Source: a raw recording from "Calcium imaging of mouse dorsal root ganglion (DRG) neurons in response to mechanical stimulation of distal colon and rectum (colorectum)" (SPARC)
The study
The authors keep mouse colorectum connected to its spinal nerves and dorsal root ganglia (DRGs) ex vivo, stimulate the colorectum mechanically and then chemically, and image the ganglia to find which neurons respond and at which spinal levels.

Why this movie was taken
It is one of many recordings, made ganglion by ganglion and stimulus by stimulus, and was not chosen for what it shows. It films the L2 DRG of a 16-week female in the zymosan group (the treatment is not described in the record). VGLUT2 sensory neurons express the calcium sensor GCaMP6f (brighter when calcium rises); few neurons in a ganglion serve the colon. The stimulus, read from the file name, is fluid flow along the colorectal lining (mucosal shear); onset times are not recorded. "Lyr2" may mean a second focal layer, which is unsure. Top: widefield fluorescence, reduced in size. Bottom: same field, aligned, each spot's rise over baseline relative to its surroundings (black none, white 4%), lightly smoothed. It hides field-wide changes; movement, focus shifts or debris can light it up, and rings or crescents are probably dust. 175 frames, 0 to 34.8 s, one in 12 kept, so brief events can be missed. Scale unknown; the record's pixel size and frame rate don't fit this file.

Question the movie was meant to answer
Do any neurons in this ganglion change their calcium signal during mucosal shear, and if so, which and when?

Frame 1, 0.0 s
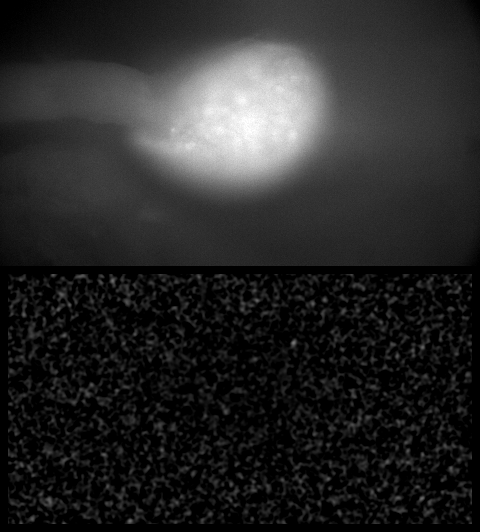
The L2 dorsal root ganglion holds the cell bodies of sensory neurons, each sending one axon out to the body and another into the spinal cord. Most serve skin, muscle and other targets, and only a few are expected to reach the colorectum. In those, shear along the lining should open mechanically gated channels in the endings. The resulting action potentials travel to the ganglion, where they open voltage-gated calcium channels in the soma, and GCaMP6f brightens as it binds the calcium. The experiment asks which somata report the flow in this way.

For now the ganglion looks close to rest. Its VGLUT2 neurons glow together as a bright oval, with scattered somata standing out against light from deeper cells, and a dimmer nerve or root joins at one end. That glow mixes sensor expression, depth and resting calcium, so a bright cell is not necessarily an active one. The rise-over-baseline map is almost all noise. One small point, near the ganglion margin away from the nerve, stands slightly above it and lies over a faint soma-like spot. It could be a neuron with slightly raised calcium, perhaps spontaneously, but a single frame cannot separate that from noise.

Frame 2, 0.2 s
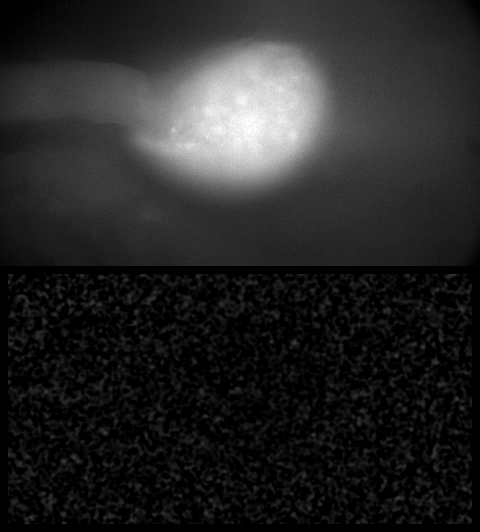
The ganglion shows no new response to shear. No further soma rises above the noise of the rise-over-baseline map, so there is no sign yet of a fresh spike volley reaching these cell bodies and letting in calcium.

The faint point near the ganglion margin, noted earlier as a possible active neuron, has dropped to about half but still stands above its surroundings. The first frame is noisier than the rest, so part of the drop may be noise. What remains could be the tail of a transient that began before filming, because somatic GCaMP6f signals in sensory neurons often take longer than 0.2 s to fade. A neuron probably does lie there: in a distension recording of this same ganglion and layer, a compact soma at the matching place brightens strongly. Flow may not have begun, so this would be earlier or spontaneous firing more readily than a reply to shear.

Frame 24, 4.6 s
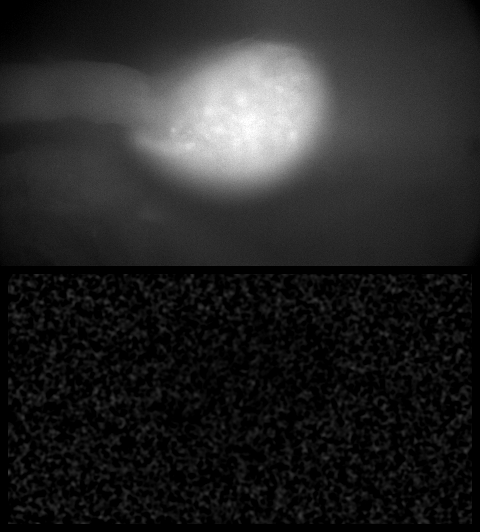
One neuron near the far margin probably enters the movie with raised calcium and clears it. Its point stays above its surroundings after the first frames and fades smoothly, with a time constant of roughly 1.4 s, until it is lost near 2 s. A slow decay at one fixed, soma-sized place fits calcium leaving the cytoplasm after spikes fired before filming began, while a single-frame flicker would not last so long. The rise is only about half a percent over these first frames, so the reading stays probable. It shows no build-up within the movie and cannot be assigned to shear.

The rest of the ganglion stays quiet, with no other soma holding a rise. In comparable recordings from mouse ganglia, a single spike lifts a soma's GCaMP6f signal by more than 3% [PMC6513768], so firing in well-focused cells should have shown. Glow from other cells would dilute the same signal from a deeper neuron. The silence therefore fits either flow that has not started or the absence of a driven colonic neuron in this plane.

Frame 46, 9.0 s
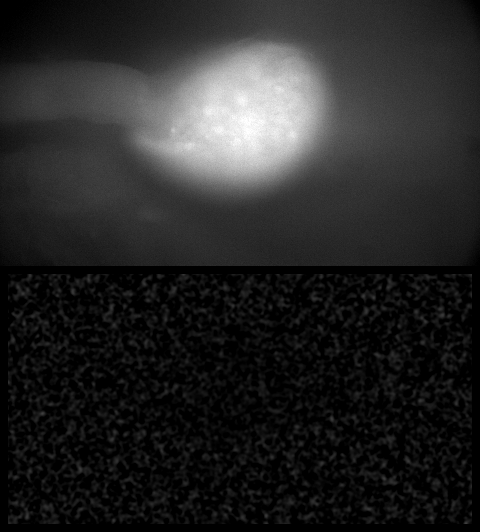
The ganglion remains at rest, with no VGLUT2 soma holding a calcium rise above the noise from 4.6 to 9.0 s. The rise-over-baseline map flickers least over the ganglion itself, probably because its bright glow makes photon noise a smaller fraction of the signal. A soma rising by a percent or two against its neighbours for several sampled frames should therefore have shown there, so the silence argues against sustained firing in well-focused cells. It says less about deeper neurons, whose signal is diluted by glow from other cells.

The whole field brightens together by about half a percent at 4.8 to 5.0 s, in the ganglion, the nerve and the empty surroundings alike. That points to illumination and not to calcium entering many neurons at once. Since the onset of flow is unknown, nine quiet seconds may still be pre-stimulus baseline, and cannot yet be read as insensitivity to shear.

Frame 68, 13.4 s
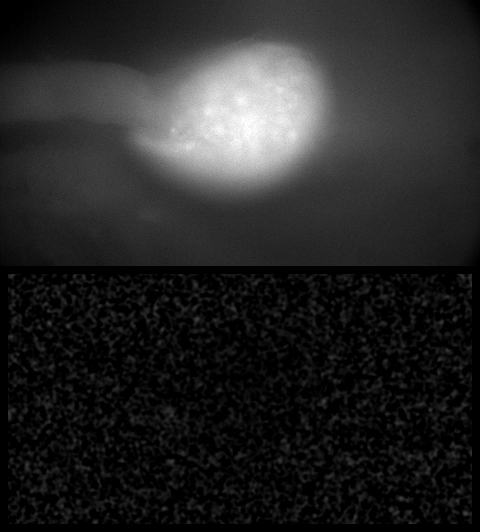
The ganglion still shows no clear response to shear. From 9.0 to 13.4 s no VGLUT2 soma holds a calcium rise above the noise, so nothing here indicates a colonic neuron firing steadily into this focal plane.

The one place to watch is the margin beside the nerve, where a faint, diffuse patch appears in the rise-over-baseline map at 13.2 to 13.4 s, over the cluster of small somata there. It measures only about a quarter of a percent. If it grows and tightens into a soma-sized spot, it could be the start of a calcium rise in one of those cells. For now a non-neural cause is likelier, because the whole field, including tissue outside the ganglion, dims by a few tenths of a percent at 13.0 s, just before the patch appears. A bright strip with a steep edge lies there, where a small change in light or position could mimic a rise. A neuron driven by a spike train would probably brighten as a compact cell body and stay raised over several sampled frames.

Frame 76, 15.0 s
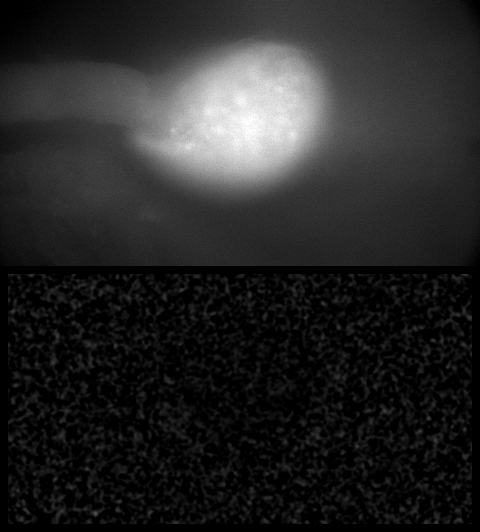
The ganglion still gives no clear response to shear. The faint patch over the small somata beside the nerve lingers, weakening around 14.2 s and looking broader and looser by 15.0 s, but it has neither brightened nor tightened into a cell body.

A VGLUT2 neuron receiving a steady spike train would probably have built up somatic calcium over these 1.6 s and stood out as one compact spot. A haze spread along several neighbours better fits a small shift of the bright, steep-edged tissue there; the ganglion is in fact drifting very slowly through this part of the movie, by far less than a soma's width. A weak rise in a deeper neuron, its light scattered by the tissue above, remains possible. Because the patch stays so close to the flicker, it cannot yet be counted as a colonic neuron.

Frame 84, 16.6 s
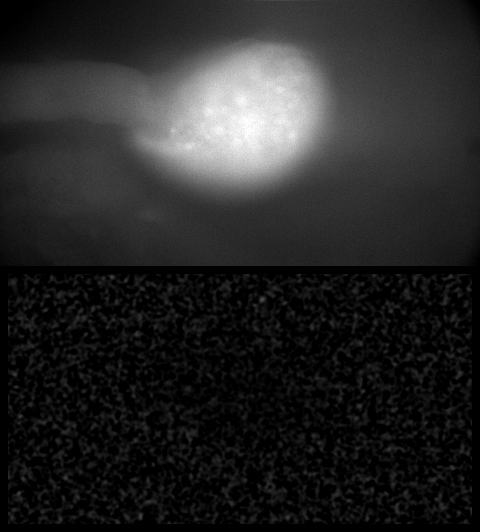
The ganglion remains without a detectable response to shear, and the possible signal beside the nerve stays marginal. The faint haze over that cluster of small somata weakens to little more than the flicker from 15.0 to 15.4 s, lifts slightly near 16.0 s and sinks again, never condensing into one cell body. A fired neuron should rise quickly and then decay, whereas this lingering, shapeless trace better fits slow tissue drift along a bright edge. A weak rise in a deeper cell is not excluded.

A new small point appears at 16.4 to 16.6 s, at or just outside the ganglion margin away from the nerve. It has no clear soma beneath it, and the map's light smoothing in time would spread a single noisy frame over its neighbours in just this way. Noise or passing debris is therefore likelier than a neuron starting to fire; persistence would be needed to change that reading.

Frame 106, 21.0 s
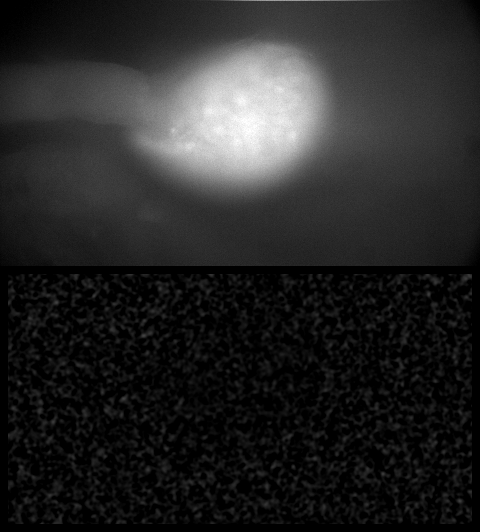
The ganglion continues without a detectable calcium response to shear: from 16.6 to 21.0 s no VGLUT2 soma brightens and holds its rise. The point at the margin away from the nerve is gone by 17.4 s, as expected of noise or debris rather than a neuron beginning to fire.

The small somata beside the nerve again show a faint, loose haze in the rise-over-baseline map, clearest at 17.4 to 17.6 s. It sinks by 18.0 s to a trace that flickers until about 20.8 s and is gone at 21.0 s. Its return to one place suggests something local, but even at its peak it is only about a fifth of a percent. A bright strip with a steep edge lies there and would be especially sensitive to small tissue movements. Small repeated calcium transients in one of those cells are not excluded. A steadily driven colonic neuron, though, should have accumulated calcium in one compact cell body.

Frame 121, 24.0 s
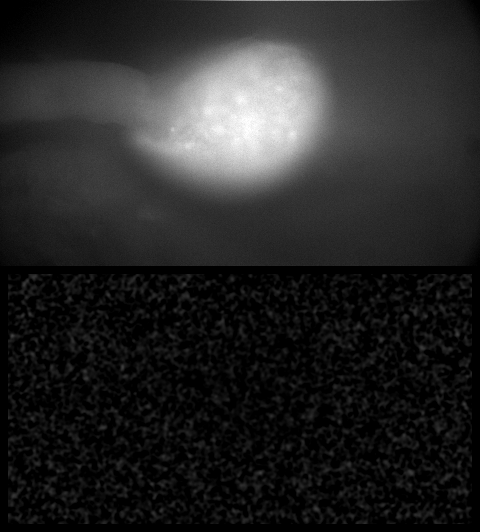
The ganglion stays electrically quiet from 21.0 to 24.0 s but begins to move: no VGLUT2 soma holds a calcium rise above the flicker, while from about 23.0 s the tissue starts rocking in a regular rhythm. Each swing is tiny, roughly a twentieth of a soma's width. The attached nerve or root swings most and the far end of the ganglion least, while tissue alongside barely moves, so the pull probably arrives along the nerve and is not camera shake. Pulsing flow in the colorectum could cause it, and this may mark the stimulus, but bath perfusion or gut contraction would look similar.

Silence would not be surprising even with flow on. In mouse, mucosal afferents make up only about 4% of mechanosensitive colonic afferents in the splanchnic nerves, against 25% in the pelvic nerve, and splanchnic cell bodies lie mainly in T10 to L1 ganglia [PMC6288476], so L2 is at the edge of that supply. This plane may simply contain no shear-sensitive colonic neuron.

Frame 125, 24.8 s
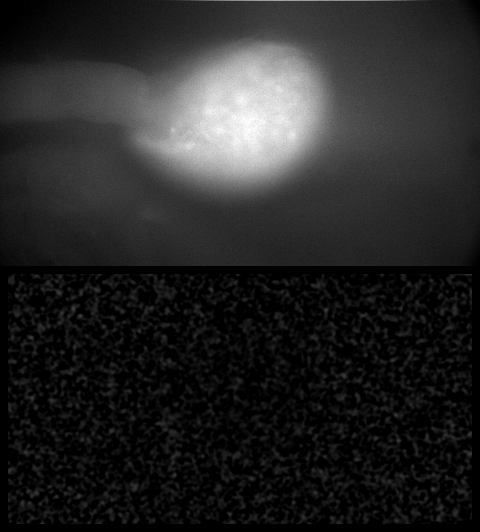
The ganglion stays at rest from 24.0 to 24.8 s: no VGLUT2 soma brightens and holds its rise, so there is still no sign of shear-driven spikes loading a cell body with calcium.

The rhythmic rocking that began near 23.0 s continues, so the tissue is being tugged without any neuron visibly responding. If the rhythm does come from pulses of flow in the colorectum, almost two seconds of it have passed without a detectable soma signal in this plane. Such silence would argue against a strong, prompt reply at the start of flow. At most a trace of loose haze returns over the small somata beside the nerve by 24.6 to 24.8 s in the rise-over-baseline map. It coincides with tissue movement and does not form a cell body, so motion explains it better than calcium entry. A weak transient in a deep neuron remains possible.

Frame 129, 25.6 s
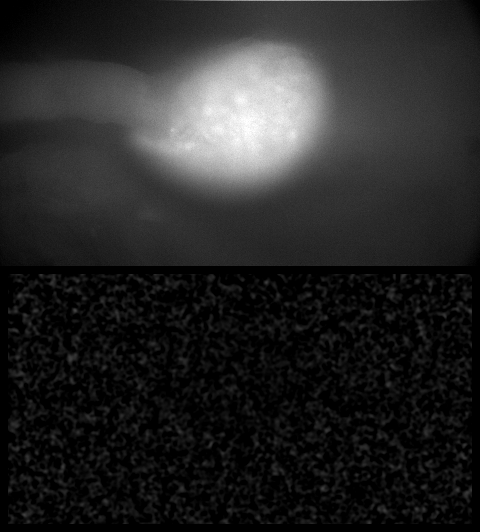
The ganglion remains at rest from 24.8 to 25.6 s, with no VGLUT2 soma showing a calcium rise that outlasts the flicker. The trace of haze over the small somata beside the nerve wavers around the noise, weaker by 25.4 s and briefly back at 25.6 s, without tightening into a cell. The tissue keeps rocking through this interval, which again ties the haze to small movement better than to calcium entering and leaving one firing neuron.

At 25.6 s a faint point appears over the attached nerve or root, barely hinted at in the sampled frame before. Axons run there, and a DRG cell body would be unexpected. Spikes can raise axonal calcium, but the dim nerve also gives a noisier fractional signal, so so brief a point is most likely noise.

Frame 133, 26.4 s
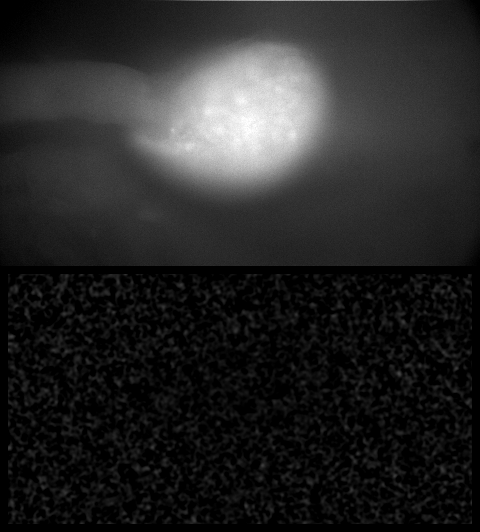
The ganglion remains at rest from 25.6 to 26.4 s: no VGLUT2 soma brightens as a compact spot, so there is still no sign of a shear-driven spike train loading a cell body with calcium. The point over the attached nerve fades through 25.8 s and is lost by about 26.0 s. So short and symmetrical a rise and fall supports noise over calcium entering firing axons, which should clear more slowly than it enters.

The haze beside the nerve also sinks back to background by 26.0 s and is absent at 26.4 s. The rocking of nerve and ganglion goes on without it, so movement alone does not always light that place and noise may supply part of it. A weak transient in a deeper neuron is not excluded, but a steadily firing colonic neuron should become more distinct as calcium accumulates.

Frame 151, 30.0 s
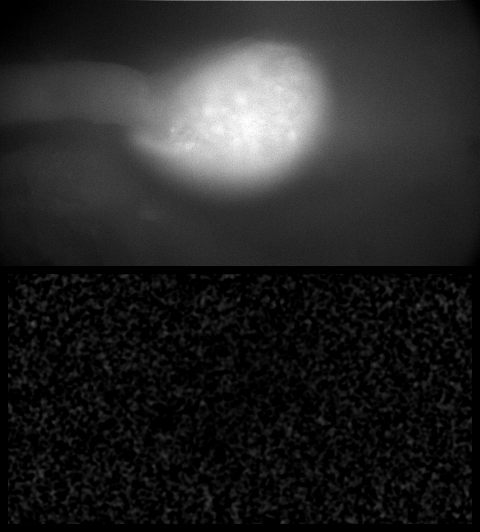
The ganglion stays at rest from 26.4 to 30.0 s. No VGLUT2 soma shows a compact rise that outlasts the flicker, so there is still no sign of a shear-driven spike train loading a cell body with calcium. A neuron firing steadily through these 3.6 s should have accumulated enough calcium to stand out in at least a few sampled frames, if it lay in good focus.

The haze beside the nerve does not return. Nerve and ganglion keep rocking together, now for about seven seconds since the movement began, yet no soma lights up in step with it. The rocking therefore neither drives a detectable volley here nor, by itself, produces false soma-sized spots in the rise-over-baseline map. That makes any compact, lasting rise easier to trust.

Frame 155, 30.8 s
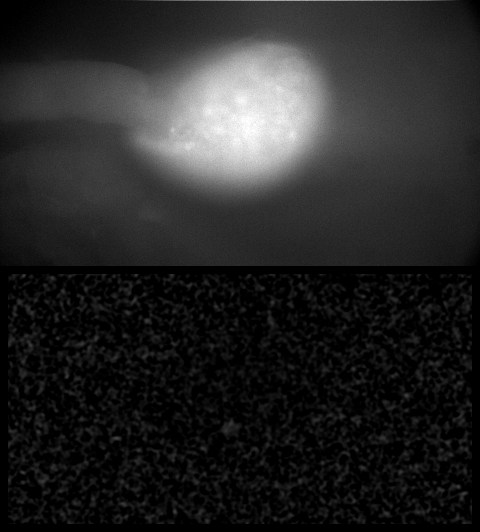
One neuron may now be starting to take in calcium, the clearest rise so far. In the rise-over-baseline map a compact patch appears inside the ganglion, between its bright centre and its flank, and away from the small somata beside the nerve. It is barely above noise at 30.4 s, faint at 30.6 s and clear at 30.8 s. That build-up in one place, where the map is usually quiet, is what a soma should show as successive spikes open voltage-gated calcium channels and GCaMP6f binds the incoming calcium.

The patch is about as wide as the larger mid-ganglion somata, which fits one cell body. No distinct soma stands out beneath it in the raw view, so the neuron is probably deeper or dimmer than its neighbours. Glow from other cells would shrink its rise to the roughly one percent seen. Rocking of the tissue is an unlikely cause, because seven seconds of it left this spot quiet. If the rise holds, activity in this neuron becomes likely, though without the flow onset spontaneous firing would remain possible.

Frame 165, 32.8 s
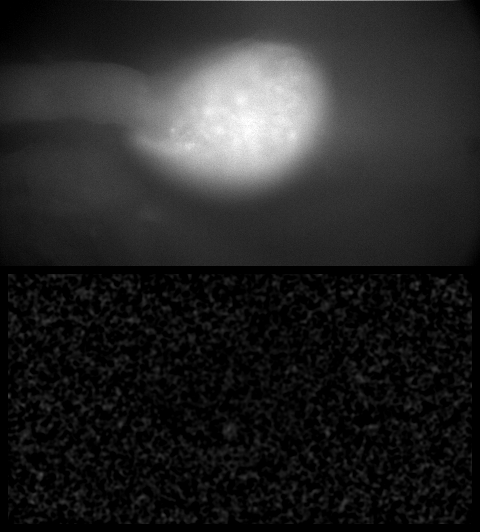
One neuron probably took in calcium and kept firing: the compact patch between the ganglion's bright centre and its flank holds its place in every sampled frame from 30.8 to 32.8 s. It levels off from about 31.0 s, near a one percent rise in the raw signal, and stays almost flat until 32.4 s before weakening a little by 32.8 s. A plateau of about a second and a half, instead of an immediate decline, suggests spikes continued to let calcium in about as fast as pumps and mitochondria removed it. A single very short burst would more likely have begun to fade at once, unless this soma clears calcium slowly.

No cell body sharpens beneath it in the raw view, so a deeper or dimmer neuron remains the likely source. A movement artefact is unlikely, since the same rocking before 30 s left this spot quiet. No other soma joins in. Whether shear drove this cell or it fired spontaneously cannot be told without the flow onset.

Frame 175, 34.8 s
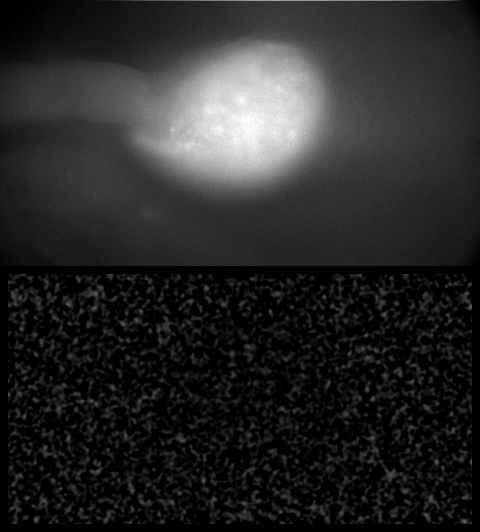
The active neuron probably falls quiet, fires once more and then returns toward rest. Its patch between the ganglion's bright centre and its flank drops to less than half of its plateau by 33.2 to 33.4 s, climbs again to nearly its former level at 33.8 s, and is almost gone by 34.6 s. The rebound is well above the noise and fits a second, shorter group of spikes. The last fall, within about 0.8 s, shows that this soma can clear calcium quickly. The earlier plateau therefore needed continued firing and was not just slow clearance after one burst.

This one neuron, active from about 30.4 to 34.4 s at roughly one percent, gives the clearest signal of the movie. In other recordings of the same ganglion a signal at the matching place also comes and goes: already raised when one distension recording starts, silent through its later large steps, and only briefly up in a second shear recording. Such irregular activity favours spontaneous firing over a reply to shear, though shear may have added to it.

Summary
The L2 ganglion houses sensory somata whose peripheral axons mostly reach skin, muscle and other targets, with only a few expected to supply the colorectum. In those few, shear should open mechanically gated channels. The spikes then travel to the soma, open voltage-gated calcium channels and brighten GCaMP6f. At the start, one soma near the far margin probably held slightly raised calcium, which faded over about two seconds, as if it had fired before filming began. No other soma then held a convincing rise until 30.4 s. Loose haze beside the nerve, mainly at 13.2 to 15 s and 17.4 s, never condensed into one cell; small drift or lighting changes explain it better. From about 23.0 s nerve and ganglion rocked rhythmically by a small fraction of a soma's width. From 30.4 s one compact patch between the bright centre and the flank rose by about one percent. It held a plateau from 31.0 to 32.4 s, dipped by 33.4 s, rose again at 33.8 s and was almost gone by 34.6 s. This was probably one neuron firing for about two seconds, pausing and firing again.

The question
The movie answers this partly. One neuron very probably changed its calcium signal, from about 30.4 to 34.4 s. Its rise is about ten times the noise at that spot, about twice that of any other place in the ganglion, and was not produced by seven seconds of the same rocking. A weaker signal near the far margin was already falling when filming began. Neither can be tied to shear, because flow onset is unknown. In other recordings of this ganglion, the main neuron's spot was active before any distension step was apparent, silent during later large steps, and briefly active in another shear run. That pattern favours spontaneous firing. Other well-focused somata showed no sustained rise, but deep neurons and events shared across the field could have been missed.

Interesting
First, the main neuron seems to switch on and off without following the stimulus. Known mucosal afferents are usually silent at rest and answer stroking with a brief burst [PMC6288476], so it may be another class of neuron or not a colonic one. It lies in a mouse of the zymosan group, but this movie cannot say whether treatment matters. Confidence is moderate that it fires irregularly and low about why. Long recordings without stimulus, followed by flow steps with logged onsets and nerve block, would separate these.

Second, the rocking from 23.0 s is largest in the nerve and smaller in the ganglion, while nearby tissue is almost still, so the pull probably arrives along the nerve. It appears to repeat about 1.7 times per second, although with five kept frames per second a faster rhythm could look the same. Pulsing flow, bath perfusion or gut contraction could cause it; the layer 1 shear recording lacks it. Movement is certain, its cause unknown. Filming colon and ganglion together, with flow on and off and with a smooth-muscle relaxant, would test it.

Third, small, crisp somata cluster where the nerve joins. They could be a small-diameter neuronal class, or simply superficial cells in better focus. Confidence is low. Confocal stacks with subtype markers and retrograde colonic tracing would show their identity and whether any serve the colon.

